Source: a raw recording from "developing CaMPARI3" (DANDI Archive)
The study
CaMPARI is a fluorescent calcium sensor that violet light converts permanently from green to red while calcium is high, marking active neurons. Its fluorescence also dims reversibly on binding calcium, the opposite sign to GCaMP. The authors expressed CaMPARI1 and candidate variants in mice with viral vectors and compared them by two-photon imaging of visual cortex.

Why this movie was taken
It is one of many recordings made for that comparison. It shows CaMPARI1 (local AAV injection) in primary visual cortex of a living P60 mouse, C10, after photoconversion; 140 µm deep by the recording's name; 950 nm excitation. Whether stimuli were shown, or the mouse was awake, is not stated. Left: fluorescence. Right: same area, dimming below each pixel's 85th percentile in noise units, white for more dimming. The clip covers 0 to 39.73 s, raw frames 1-1200 of 9640 at 30 Hz, 8 averaged per frame (about 0.27 s), cropped and smoothed in time and space. The excerpt was placed using the authors' traces, so is not random. Motion and bleaching are uncorrected; these, stray light, vessel shadows and noise can also appear on the right. Scale unknown.

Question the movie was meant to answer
Does CaMPARI1 fluorescence change over time in this field, and if so where, when, and is it local or widespread?

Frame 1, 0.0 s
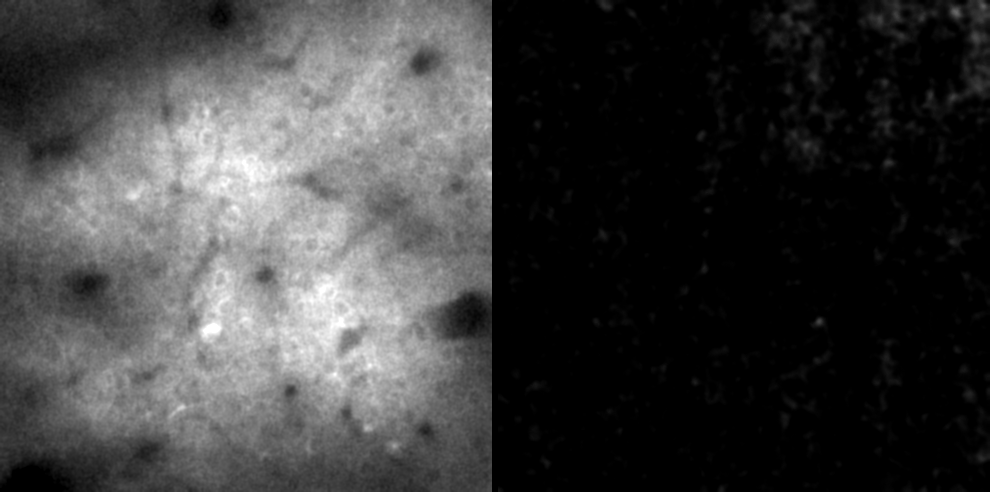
This is upper cortex, probably layer 2/3 of mouse V1, where excitatory and inhibitory neurons sit in dense neuropil of dendrites, axons and synapses. When a neuron fires, voltage-gated channels admit calcium, which pumps and exchangers clear over hundreds of milliseconds to seconds. CaMPARI1 binds that calcium through its calmodulin domain and dims reversibly, so activity should appear as a loss of fluorescence. Violet light has already been given, so what matters here is this reversible dimming, probably in the remaining unconverted green protein; the movie tests whether it occurs in single cells or across the neuropil.

Many somata appear as small bright rings around darker centres, as expected if the sensor fills the cytoplasm and is kept out of the nucleus. Neuropil supplies most of the diffuse glow, while a few solidly bright cells may carry more sensor. Blood vessels, which lack the sensor, leave dark spots and branching gaps.

At this moment most of the tissue is near its own bright level, consistent with low calcium. Only weak, patchy dimming marks one edge region, plus a faint soma-sized or smaller spot elsewhere. The patch is streaky and follows no cell outlines, so neuropil calcium, motion or stray light could each explain it; one frame cannot decide.

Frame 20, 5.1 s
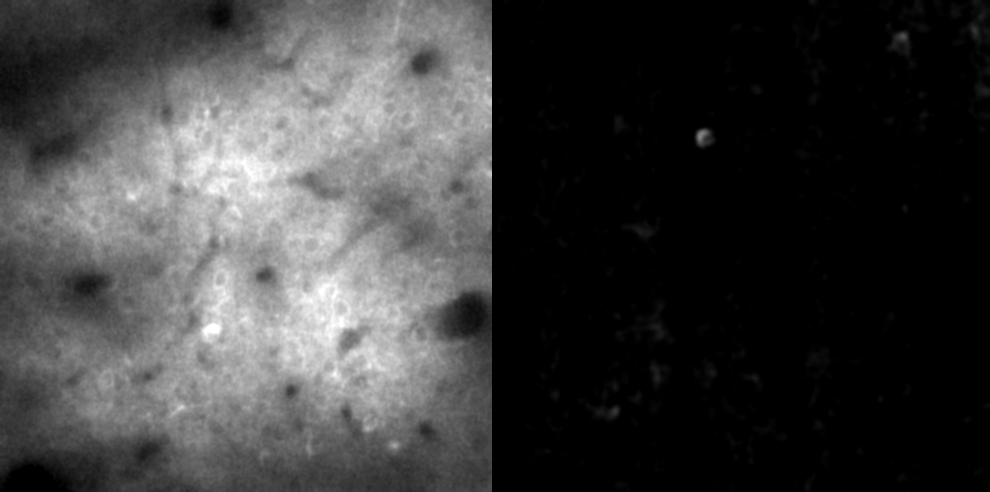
One neuron has probably fired a burst: between 3.5 and 4.5 s the brightest ring-shaped soma in the field loses about 11% of its fluorescence relative to its neighbours while the surroundings stay quiet, and it is still dimmed at 5.1 s. The dimming forms a ring around a weaker centre that matches this cell's own bright rim, as expected when calcium-bound CaMPARI1 dims in cytoplasm surrounding a sensor-poor nucleus; the rim almost vanishes against the neuropil. Rapid onset fits calcium entering through voltage-gated channels during spikes; persistence could reflect continued firing, slow calcium clearance or slow release from the sensor, since CaMPARI1 unbinds calcium slowly (PMC6202339). The tissue barely shifts, so motion is a much weaker explanation.

By 5.1 s a second, fainter compact spot near the edge and some patches lacking clear cell outlines also dim; these could be other somata or neuropil, but remain unproven. The earlier diffuse edge dimming has mostly faded after appearing as shifting streaks that cross tissue boundaries, which makes stray light or noise likelier than neuropil calcium.

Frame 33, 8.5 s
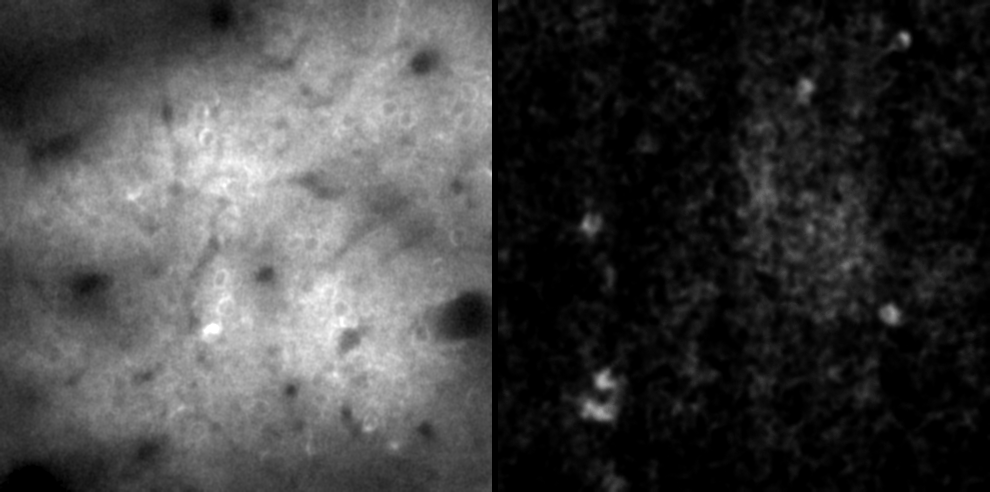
Activity has passed from one neuron to several scattered ones. The bright ring-shaped soma regains its fluorescence, half recovered by about 6.4 s and level with its neighbours by about 8 s, so its dimming is reversible within about 4 s, as expected when calcium is pumped out and slowly leaves the sensor. Meanwhile a tight group of three bodies dims: one peaks near 6.9 s and is mostly recovered by 8.5 s, its neighbour peaks near 8.0 s, and the third stays dimmed throughout. It grew from one of the indistinct patches at 5.1 s, which now looks like an early cellular response. These staggered time courses point to separate cells that may share input. Separate compact spots join by 6.1 to 7.5 s, favouring staggered firing over tissue motion.

From 6.9 s a weaker, grainy dimming spreads across the central neuropil, with a smaller fall across the rest of the field. Synaptic calcium could cause it, but its smooth spread and straight banding across cells leave stray light or blood absorption open. Fine detail is unchanged, so focus drift is not needed.

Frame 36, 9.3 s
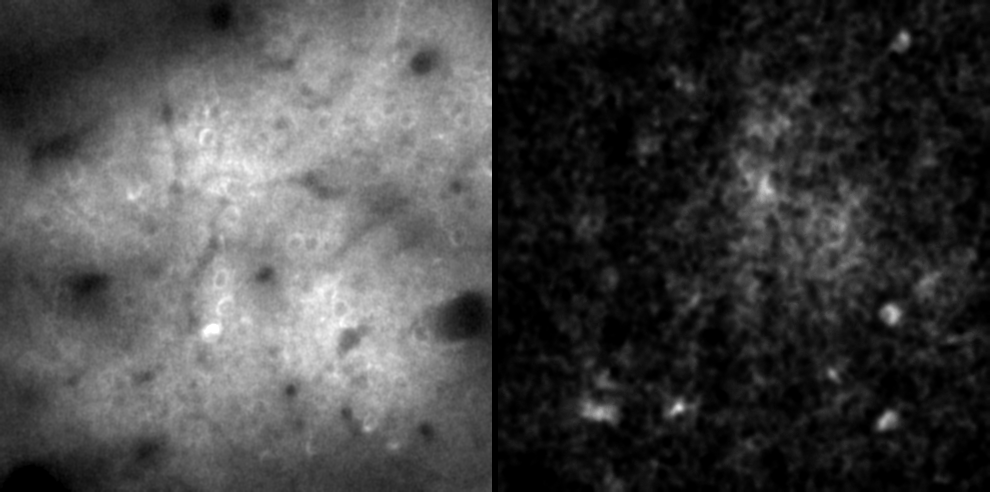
Activity is handed on again: at least two more neurons probably begin firing as others recover. From about 8.5 s, two compact, soma-sized sites dim well apart and strengthen to 9.3 s, with a smaller spot between them that could be a process or part of a soma. Their near-simultaneous onset could reflect shared input, though chance is possible with so few cells. Meanwhile two earlier cells regain most of their fluorescence, and in the tight group one member recovers faster than its neighbour, so the group contains sources with separate calcium time courses. One isolated soma stays strongly dimmed throughout, suggesting continued firing or slow clearance. Such opposite changes at once are hard to explain by one brightness change or tissue shift.

The central neuropil dimming deepens and becomes patchier, with a compact focus from 8.8 s. It grows in step with a shallower dimming of the whole field. Its persistence for over 2 s and weaker banding make summed calcium in dendrites and axons more plausible, but blood absorption remains possible.

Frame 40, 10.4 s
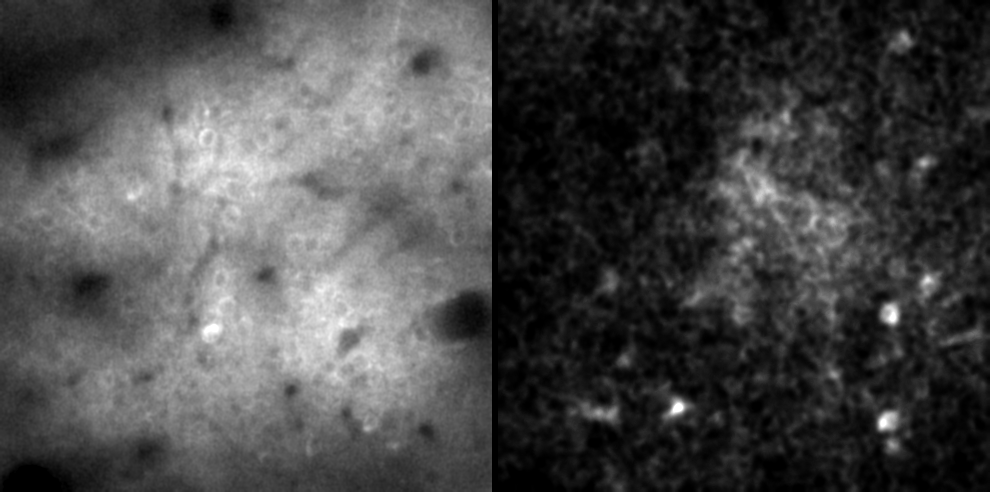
More neurons are joining the active set while calcium keeps building in those already responding. The two somata that began dimming near 8.5 s strengthen steadily to 10.4 s, which fits repeated spiking outpacing calcium clearance better than a single brief burst, although temporal smoothing and slow sensor kinetics also stretch the rise. A third cell-sized site, next to the isolated soma, grows gradually through the interval, and two fainter spots emerge by about 9.9 s, one beside the lower soma. Two members of the tight group have recovered while the third holds its dimming, and the isolated soma stays strongly dimmed.

The central neuropil dimming deepens and gains structure: small rounded areas are spared, and a thin oblique line runs from its compact focus. Calcium in neurites around less responsive somata could produce this pattern, the line perhaps being a dendrite, but a capillary or blood absorption remains possible. Thin streaks also appear along opposite borders of the large vessel from about 9.6 s, and its dark lumen widens by roughly 5%, so dilation fits them better than a neurite or a sideways shift.

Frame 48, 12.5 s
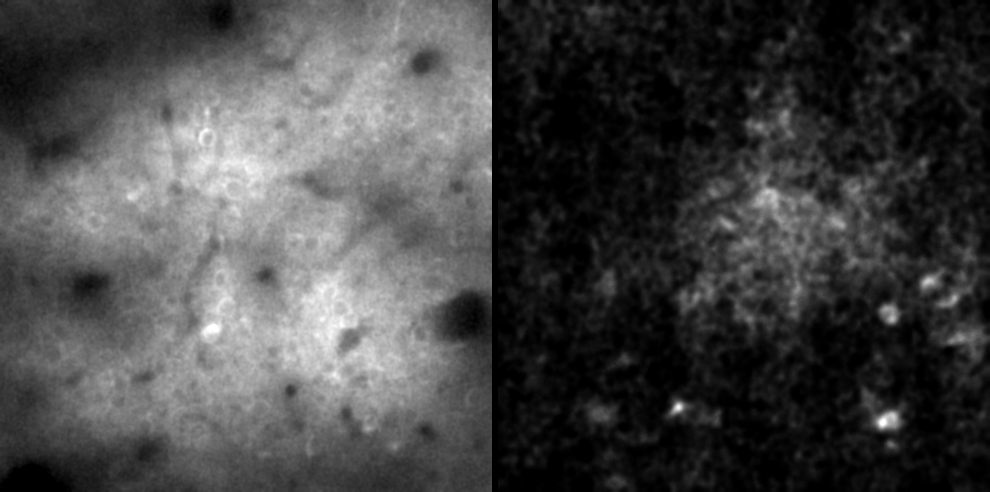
Calcium clearance now overtakes entry in some of the active neurons while others hold on. The isolated soma, dimmed since about 5 s, stays strong to about 11.7 s, then clearly recovers by 12.5 s, leaving a fainter ring as expected for sensor in cytoplasm around a nucleus. The two sites that began together near 8.5 s still keep most of their dimming: the lower soma has barely changed and its partner, beside a thin bright process, has lost about a fifth. From about 11.2 s a short, thin line extends from the lower soma, perhaps a proximal dendrite carrying calcium from back-propagating spikes. Two fainter cells in the upper tissue also fade.

The central dimming becomes broader and more even by 11.5 s, when it reaches about 9% against 4 to 5% across the rest of the field, then weakens, and the oblique line dissolves, weakening the single-dendrite reading. Neuropil calcium remains possible, but blood absorption fits such a field-wide change too. The streaks on both borders of the large vessel strengthen as it reaches its widest, about 6% above its starting width, which supports dilation; a compact spot nearby is probably a neuron.

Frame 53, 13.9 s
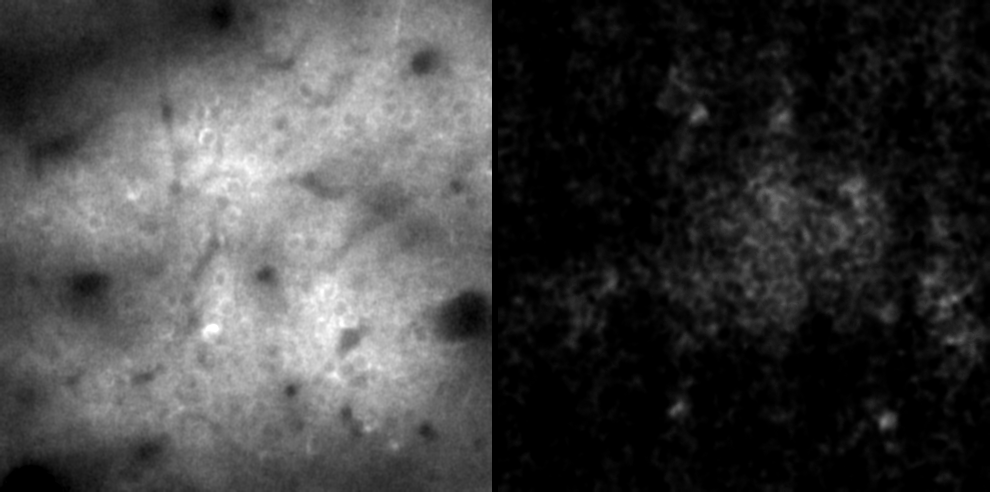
Calcium clearance now outpaces entry in most of the active cells. The lower soma, the strongest responder at 12.5 s, regains fluorescence steadily but still keeps about two thirds of its dimming at 13.9 s; the site that began with it keeps nearly half, and the isolated soma, which began earlier, under a third. Such gradual decays fit pumps and exchangers lowering calcium as firing slows, with slow sensor release stretching them. The two sites that began together also decay nearly together, as expected for shared input. The whole field brightens too, so a shared change probably adds to the apparent recovery.

The central dimming weakens more slowly and its compact focus dissolves by about 13.3 s. A compact site at its margin instead strengthens until about 13.3 s and persists, perhaps another soma or dendrite becoming active.

From about 13 s a small new spot appears beside the bright ring-shaped soma, where a small bright body lies. That body loses fluorescence while the ring beside it stays put and keeps its contrast, so calcium in a small soma or process is likelier than movement. The large vessel stays wide, and patchy dimming persists beside it.

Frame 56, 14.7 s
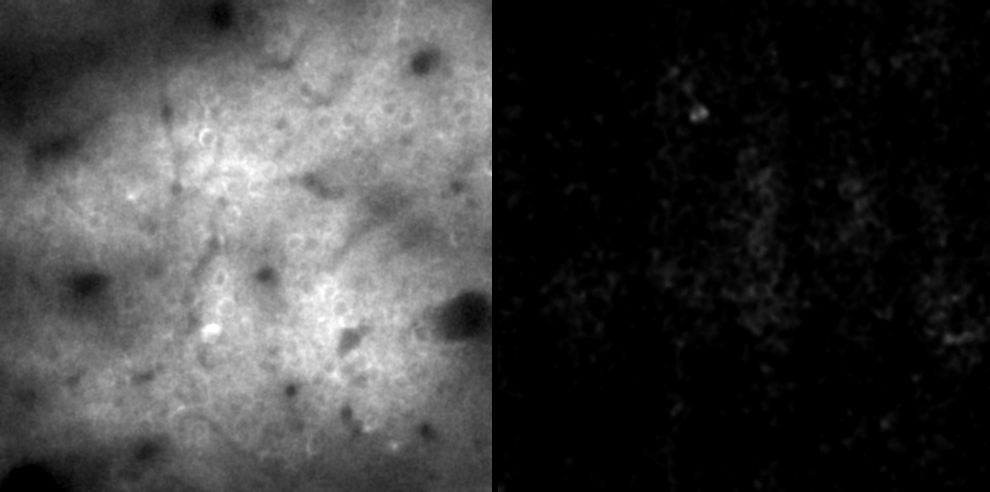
Cortical tissue returns almost to its low-calcium level here, with one compact site resisting. Between 13.9 and 14.7 s the central neuropil and most remaining soma-sized spots regain fluorescence together, though the lower soma keeps about a third of its dimming, and the site at the neuropil margin shrinks to a faint trace. Calcium clearance after network activity subsides could do this, but so near-simultaneous a recovery across cells, neuropil and distant tissue suggests that a shared change such as blood absorption contributes. Fine cellular detail stays constant throughout, so refocusing is not needed.

The small spot beside the bright ring-shaped soma stays dimmed by about 7 to 9% relative to its neighbours, keeping a compact, two-lobed form. Its survival while everything around it brightens, with no shift of the ring beside it, makes sustained calcium in a small soma or process the best explanation.

Central dimming thins to an elongated strip and a weaker patch, matching no clear cell. Beside the large vessel only a thin residue remains, as expected if it has begun to narrow.

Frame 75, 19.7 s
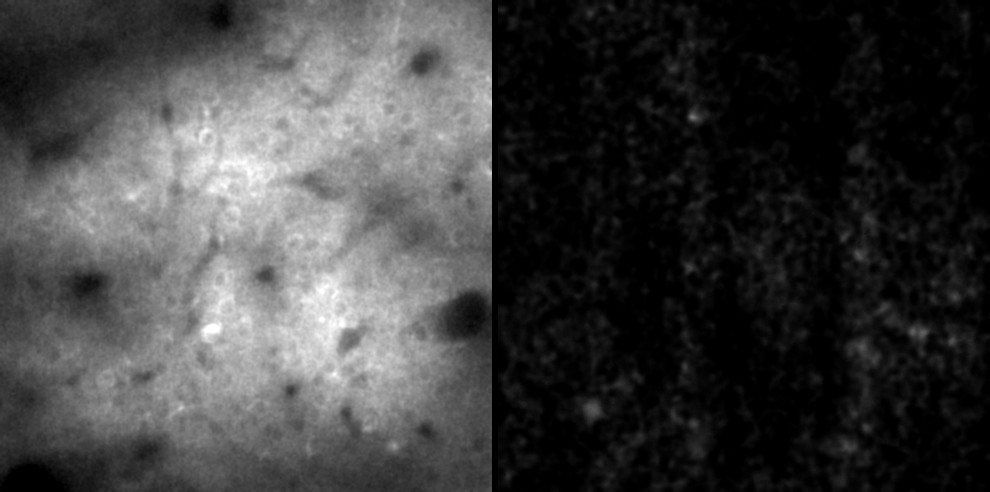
Calcium stays low in most of the tissue until about 17 s, then weak dimming returns broadly. The central strip and the residue beside the large vessel regain fluorescence by 16.3 to 17.1 s, completing the recovery. The small spot beside the bright ring-shaped soma outlasts them, then recovers about half its fluorescence by 18 s and lingers below its starting level; partial reversal fits a slow fall in calcium better than a permanent displacement.

At 17.1 s one small soma-sized site a few cell widths below that ring dims and is almost gone by 18.9 s, probably a brief burst in a single neuron.

From about 18 s grainy dimming grows across the field in straight bands that cross cells and vessels, about 2% by 19.7 s. Ring-shaped somata keep their sharpness, so a shared brightness change or blood absorption explains it better than focus or neuropil calcium alone. Within it, a compact site beside the large vessel appears at 18.9 s and persists, overlapping a ring-like soma, so it may be a neuron starting to fire. Another soma-sized spot far across the field is clear by 19.7 s; it overlaps part of the tight group that dimmed near 7 s, so it may be one of those cells again.

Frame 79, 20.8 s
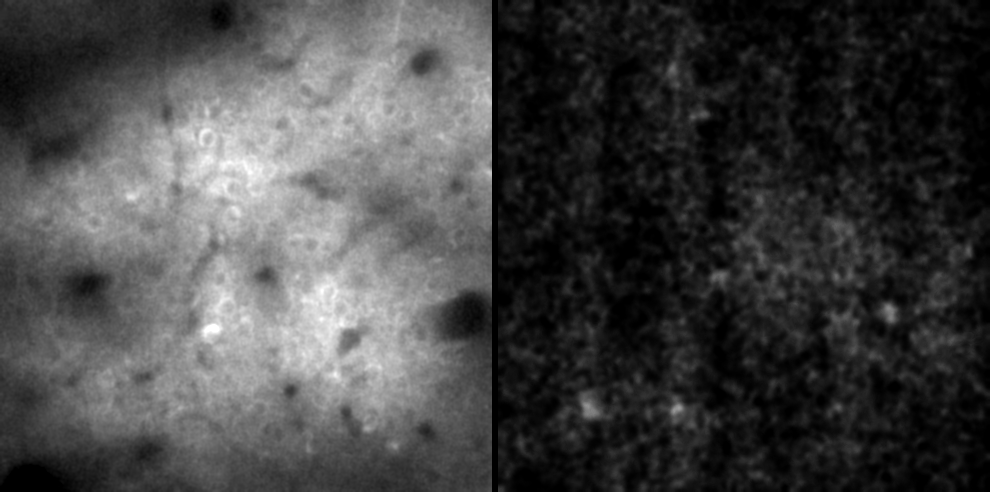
Several neurons from the first round probably fire again as calcium-like dimming returns to the central neuropil. A compact site near the large vessel emerges at about 20.0 s and is strong by 20.3 s; it is the isolated soma that held its dimming from 5 to 13 s. The smaller site next to a thin bright process comes back more slowly, from 20.3 to 20.8 s, at the exact place that dimmed from 8.5 s. The distant soma-sized site stays in place within the area of the earlier tight group and persists through 20.8 s, so sustained calcium is likelier than noise. Repeated recruitment of the same cells fits a returning input. A cap-shaped spot by the central region also holds from 20.3 s, perhaps cytoplasm on one side of a nucleus.

The central dimming deepens from 20.3 s where it did near 10 s, again sparing tiny dark patches, while distant tissue dims about half as much. Summed neurite calcium is plausible for the central excess, but blood absorption or a shared brightness change still fits the field-wide grain.

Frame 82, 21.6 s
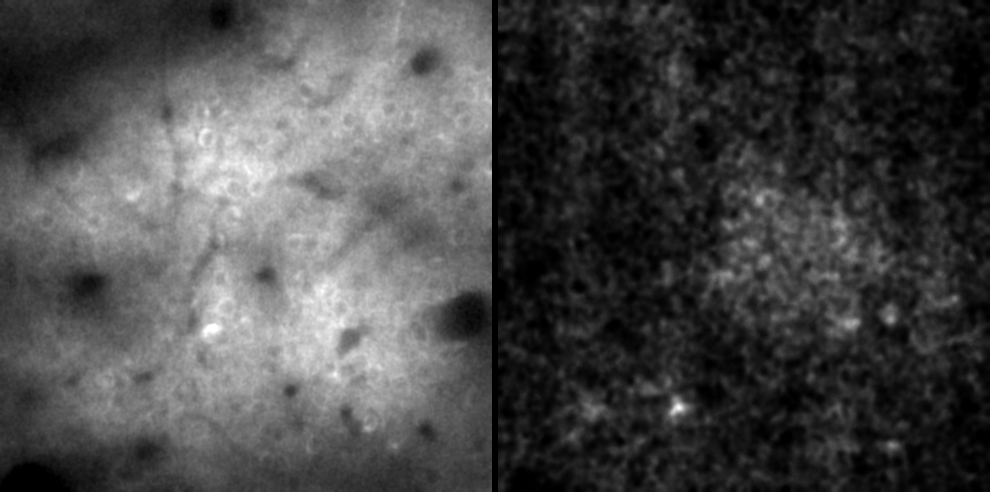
Neurons in this second round now diverge, while calcium-like dimming keeps building in the central neuropil. The distant soma begins to regain fluorescence by 21.6 s, as expected if its firing stops and calcium is pumped out. The small site beside the thin process instead strengthens steadily from 20.3 s and becomes the strongest responder, probably through continued spiking, as it was among the strongest in the first round. The isolated soma near the large vessel holds about half of its first-round dimming, and a ragged patch beside it condenses by 21.6 s into a soma-sized spot, perhaps another neuron being recruited.

The central dimming rises smoothly and stays in its earlier territory, while several foci sharpen within it, including one at its upper margin from 21.1 s. With one cell recovering meanwhile, a uniform brightness change cannot explain everything. Summed neurite calcium with a few active somata fits the grain, but blood absorbing more light above this patch could produce the same slow, localised rise. In V1, even a calcium-insensitive fluorophore dims by such hemodynamic occlusion (PMC12119086).

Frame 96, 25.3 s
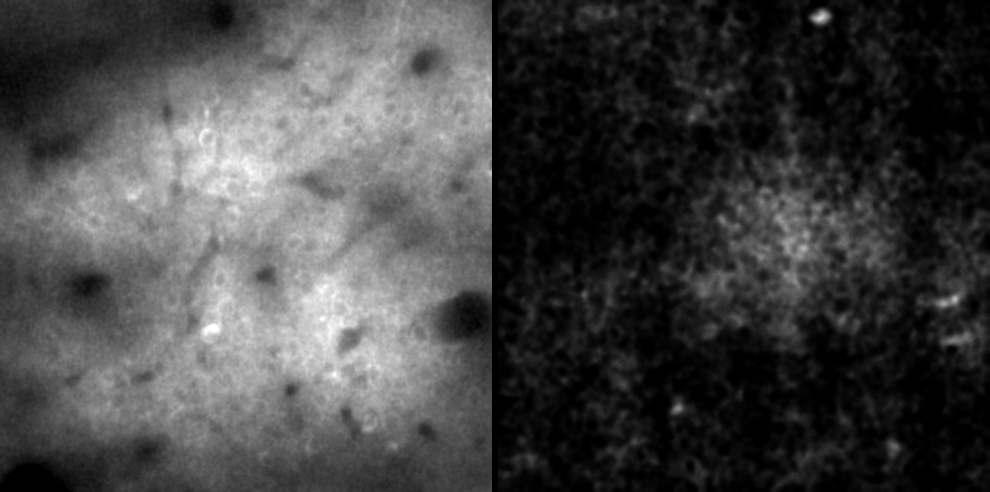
Blood flow may now be responding to the second round of activity. Thin streaks strengthen along opposite borders of the large vessel from about 21 s, and its dark lumen widens by about 5% by 23.5 s and stays wide to 25.3 s, as expected if sensor-free blood displaces fluorescent tissue; a sideways shift should dim mainly one border. The widening begins about a second after the somata, as neurovascular coupling would predict, and the same vessel also widened in the first round.

Meanwhile individual neurons turn over. The strongest responder, beside the thin process, holds until 24.0 s and still keeps about two thirds of its dimming at 25.3 s, fitting slow calcium clearance after sustained firing. A small bright cell body strengthens to 24.0 s, then fades; it is the faint spot seen beside the lower soma near 11 s, so another neuron has fired in both rounds. At 24.8 s a distant new site dims sharply and persists, probably another neuron firing.

The central dimming peaks near 23.5 s at about 9%, loses its foci, then weakens only modestly, while the rest of the field dims by 4 to 5%. This smooth, shared course makes blood absorption more likely, without excluding neuropil calcium.

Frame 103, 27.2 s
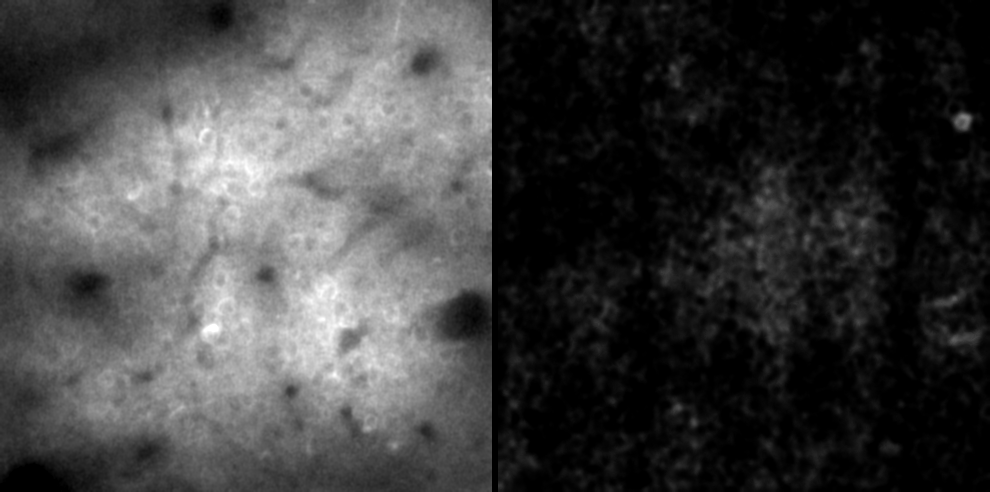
A new neuron probably starts firing as the second round of activity subsides. At 26.7 s a soma-sized ring dims in tissue that had been quiet, and it strengthens steadily to 27.2 s around a weaker centre. Calcium acting on cytoplasmic CaMPARI1 around a sensor-poor nucleus would look like this, as in the first cell near 4.5 s. It grows while its surroundings brighten, so a shared brightness change cannot explain it. The distant site that dimmed at 24.8 s fades through 26.1 s and is largely gone by 26.7 s, fitting a brief burst followed by calcium clearance.

The central neuropil recovers steadily, from about 7 to 8% below its bright level at 25.6 s to about 5% at 27.2 s. A straight, narrow band stands out through it near 25.9 s, crossing cells and extending beyond the patch, which favours stray light or another optical cause over neurites for that part. The large vessel stays wide to about 26.7 s and its paired streaks weaken by 27.2 s, as expected if it is only now narrowing again.

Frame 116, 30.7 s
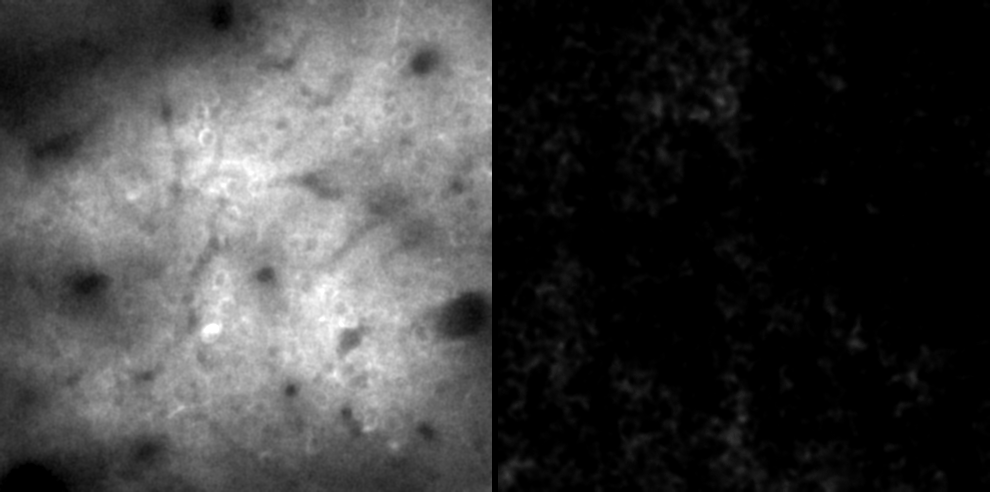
The neuron that dimmed as a ring at 26.7 s probably keeps firing for about two more seconds, then clears its calcium. Its soma stays strongly dimmed to 28.8 s, has lost about half of that dimming by 29.6 s, and keeps under a third at 30.7 s. That plateau and recovery fit sustained spiking followed by calcium extrusion and release from CaMPARI1. The surrounding tissue also brightens, but too little to explain so large a change at one cell.

The second round of activity has otherwise ended. The large vessel narrows back close to its resting width between about 27 and 30 s, and its paired streaks disappear. The central dimming fades over the same period, each being half recovered near 27.7 s, so one vascular cause could serve both, though clearing neurite calcium could also run in parallel.

From 29.6 s a small focus appears beside a smaller vessel and persists, while patchy dimming remains near the bright ring-shaped soma. Neither outlines a cell, so calcium in neurites and a slight vascular change remain equally likely.

